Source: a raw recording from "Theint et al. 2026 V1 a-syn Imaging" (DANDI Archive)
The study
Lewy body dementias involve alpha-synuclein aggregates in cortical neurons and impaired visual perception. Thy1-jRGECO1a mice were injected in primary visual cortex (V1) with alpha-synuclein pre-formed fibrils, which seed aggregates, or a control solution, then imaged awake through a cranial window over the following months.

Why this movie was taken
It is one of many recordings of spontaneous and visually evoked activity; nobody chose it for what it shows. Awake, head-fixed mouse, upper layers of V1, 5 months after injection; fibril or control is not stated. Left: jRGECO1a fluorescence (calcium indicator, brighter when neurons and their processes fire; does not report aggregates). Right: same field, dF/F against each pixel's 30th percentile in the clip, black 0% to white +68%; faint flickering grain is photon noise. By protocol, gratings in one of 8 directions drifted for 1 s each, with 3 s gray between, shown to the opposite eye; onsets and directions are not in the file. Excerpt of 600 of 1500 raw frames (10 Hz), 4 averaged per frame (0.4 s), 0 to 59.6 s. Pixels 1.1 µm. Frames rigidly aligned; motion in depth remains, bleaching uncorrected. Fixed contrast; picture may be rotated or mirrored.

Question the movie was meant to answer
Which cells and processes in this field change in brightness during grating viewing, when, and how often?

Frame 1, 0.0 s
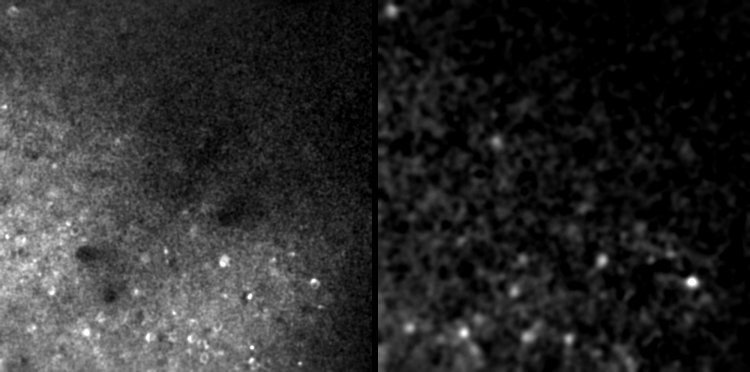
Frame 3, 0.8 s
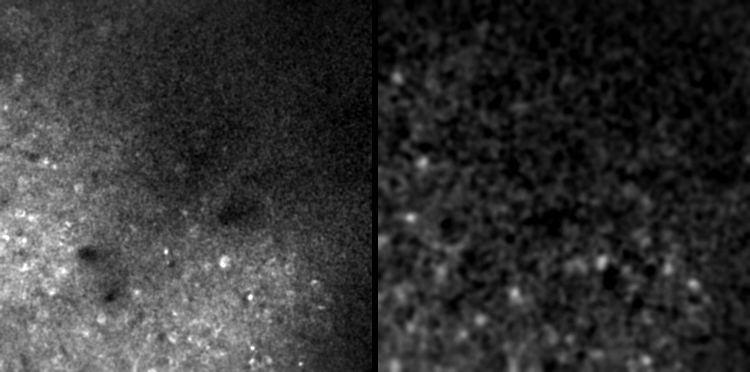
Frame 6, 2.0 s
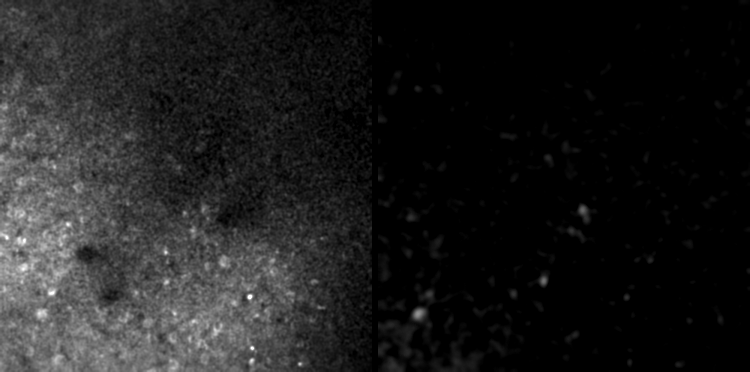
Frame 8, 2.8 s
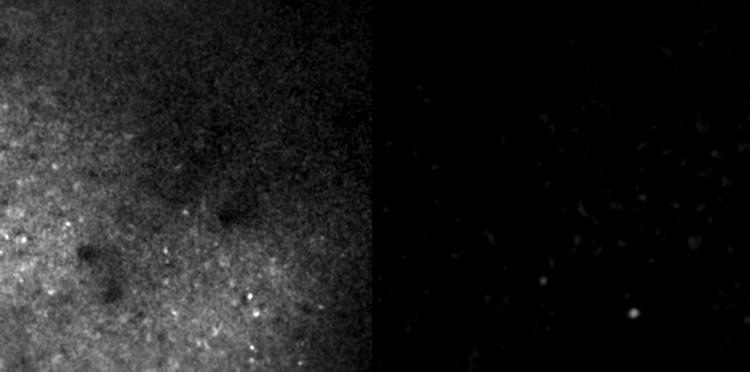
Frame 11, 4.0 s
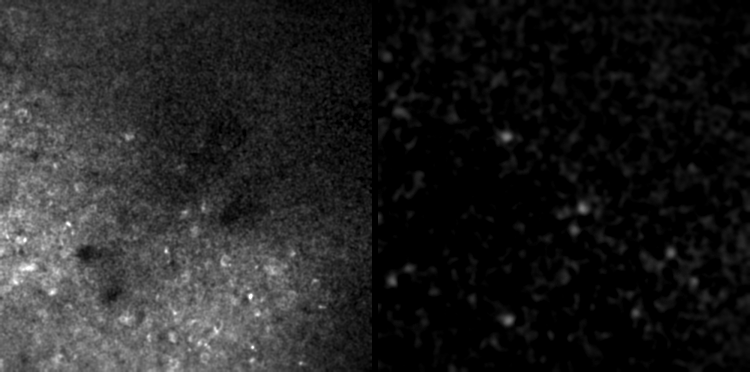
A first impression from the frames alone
Neuropil and out-of-focus signal of the whole field swings by 15 to 20% with a period of about 4 s. Seen: tissue in cell-rich and cell-poor regions falls and recovers together about every 4 s to the end, visible as dark bands across the kymograph. Compact bright spots keep their brightness through the lows. Known: gratings evoke reliable neuropil calcium in mouse V1, and the protocol cycle is 4 s. Inference: this is visually paced calcium in axons, dendrites and out-of-focus cells. A depth shift or blood absorption should also dim the compact spots. The swing is larger and more regular than in the other recordings named in the summary, which the background does not explain. Stimulus-locked arousal could amplify it.

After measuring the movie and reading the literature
Visual cortex background glow repeats every four seconds
While a mouse was shown gratings scheduled every 4 seconds, the glow of its whole imaged patch of visual cortex rose and fell by about a fifth every 4 seconds, most likely because fine nerve processes respond to the repeating stimulus, as is already known, though stimulus times were not available to prove it.

The tests that would prove the cause could not be run: there are no stimulus onsets, no calcium-insensitive channel, no screen-off recording of this mouse, and no running, pupil or depth data. What is seen is a rhythm; that the screen drives calcium is inferred.

The rhythm is real. Field brightness swings by 19%, a median of 19% per cycle over 15 cycles. The period is 3.97 s and the minimum stays within a three-bin window in 15 of 15 cycles. In 484 of 484 blocks, 4 s is the dominant period. It is in the raw-intensity panel and in never-clipped pixels (19.3%), so display, baseline choice and averaging did not make it. Its cycle-locked part is the largest of six movies, but the total swing is not.

The protocol repeats every 4 s. A clear 4 s component is in 4 of 5 grating movies, from three mice; the fifth is marginal. It is absent in the one black-screen movie, from another mouse.

Is it calcium? Monitor light would add equally everywhere, but amplitude follows local brightness. A laser, detector or absorption change would scale every bright spot. The contrast of the 40 least variable spots does not follow the field: slope 0.06, or -0.09 when chosen on other cycles; an imposed gain is recovered at 0.88-1.04 and added diffuse light at about zero. Against this, 8 of the 40 have slopes of at least 0.5, top-contrast spots average 0.34, and variable spots scale about one to one. The last fits active cells sharing the drive, but on its own would also fit a gain change. Stable spots also look dimmer in raw brightness, because diffuse light covers them. Blurring the black-screen movie in step with the rhythm made no field swing, though this only approximates depth motion; a small depth part remains possible because image similarity covaries with the signal. A small hemodynamic part, as seen with GFP, and stimulus-locked arousal also remain.

Local cell events are scarcer during the fall, but a null that keeps cells synchronous gives p = 0.0545, so this is weak support.

The nearest known result is that V1 neuropil responds to gratings strongly, reliably and coherently over at least 200 µm (PMC5519560). The source paper could not be read. What remains open is the shape: high for 70% of the cycle with one trough, unlike the brief peaks of mouse 933. That may be suppression or an ON-OFF gap; stimulus-inhibited cells are already described. Onset times should be obtained first.

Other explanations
1. Laser, detector or blood-absorption change as the main cause: about 5%. Predicts stable-spot slope near 1; measured 0.06 and -0.09, but 8 of 40 spots are at or above 0.5. A GFP study saw grating-evoked decreases in V1, with peaks typically an order of magnitude below GCaMP6f. A 1-3% absorption part is not excluded.
2. Monitor light: about 1%. Predicts a similar addition everywhere; amplitude instead follows brightness (intercept 0.08 units, r 0.95).
3. Depth shift: about 4%. Residual sideways shift does not follow the signal (r 0.19, -0.07). Simulated blur up to 1.5 px added no field swing (5.4% before and after) but gave spot slopes of 1.15, unlike the data. In-plane blur is not real depth motion. Template correlation does covary with the signal (r -0.44) and fine contrast changes by -4 to +3%, so a minor part is possible.
4. Stimulus-paced arousal or movement as the main drive: about 5%. Would also be calcium; untestable here.
5. Spontaneous 0.25 Hz rhythm or breathing alias: under 1%, since the period matches the protocol in 4 of 5 grating movies.

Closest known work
Nearest: PMC5519560 (opened). Two-photon neuropil in layer 2/3 of mouse V1, gratings 0.5-0.6 s with 1.5 s gray. Same: strong neuropil responses, more reliable than cells, coherent to at least 200 µm. Differs: OGB and GCaMP6s, no alpha-synuclein model, known onsets. Left as new: only a new indicator and mouse, and the untested plateau-and-trough shape.
- PMC13496207 (opened in passages): visual cortex cells are stimulus-activated (ramp-down) or stimulus-inhibited (ramp-up) under repeated 0.2 s audiovisual stimuli. Could explain such shapes; cells, not neuropil.
- PMC12119086 (opened): GFP control with grating-evoked hemodynamic decreases; smaller than calcium signals.
- PMC6181368 (opened in passages): Thy1-jRGECO1a V1 cells, half-decay 110-180 ms; no neuropil result in the passages read.
- PMC8643497 (opened in passages): alpha-synuclein seeding with cortical imaging; neuropil only as contamination.

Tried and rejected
- Phase from recording start: the fundamental peaks at 3.63, 3.37, 3.78, 0.96 and 2.94 s in the five grating movies. Not consistent, and start delay unknown, so not used.
- Cell-event clustering as proof: with cycles rotated whole, p is 0.0545 here; other grating movies 0.24, 0.09, 0.08 and 0.03. Demoted to weak support.
- Top-contrast spots as the stable set (0.34±0.14): they include active cells (inference).
- Spot slope in the black-screen movie (-0.46±0.15): global signal varies by only 1.2% SD there; uninformative.
- Processing as cause: the swing is in the left panel, so the dF/F baseline did not make it. Averaging 4 raw frames, trimming and rigid alignment cannot create a field-wide 4 s swing, and the black-screen movie processed alike has none. Clipping: never-clipped pixels swing 19.3%. The excerpt is 60 of 150 s; persistence outside it was not seen.
- A control script failed on formatting and was rerun.
- Fibril effect: blinded, not testable.

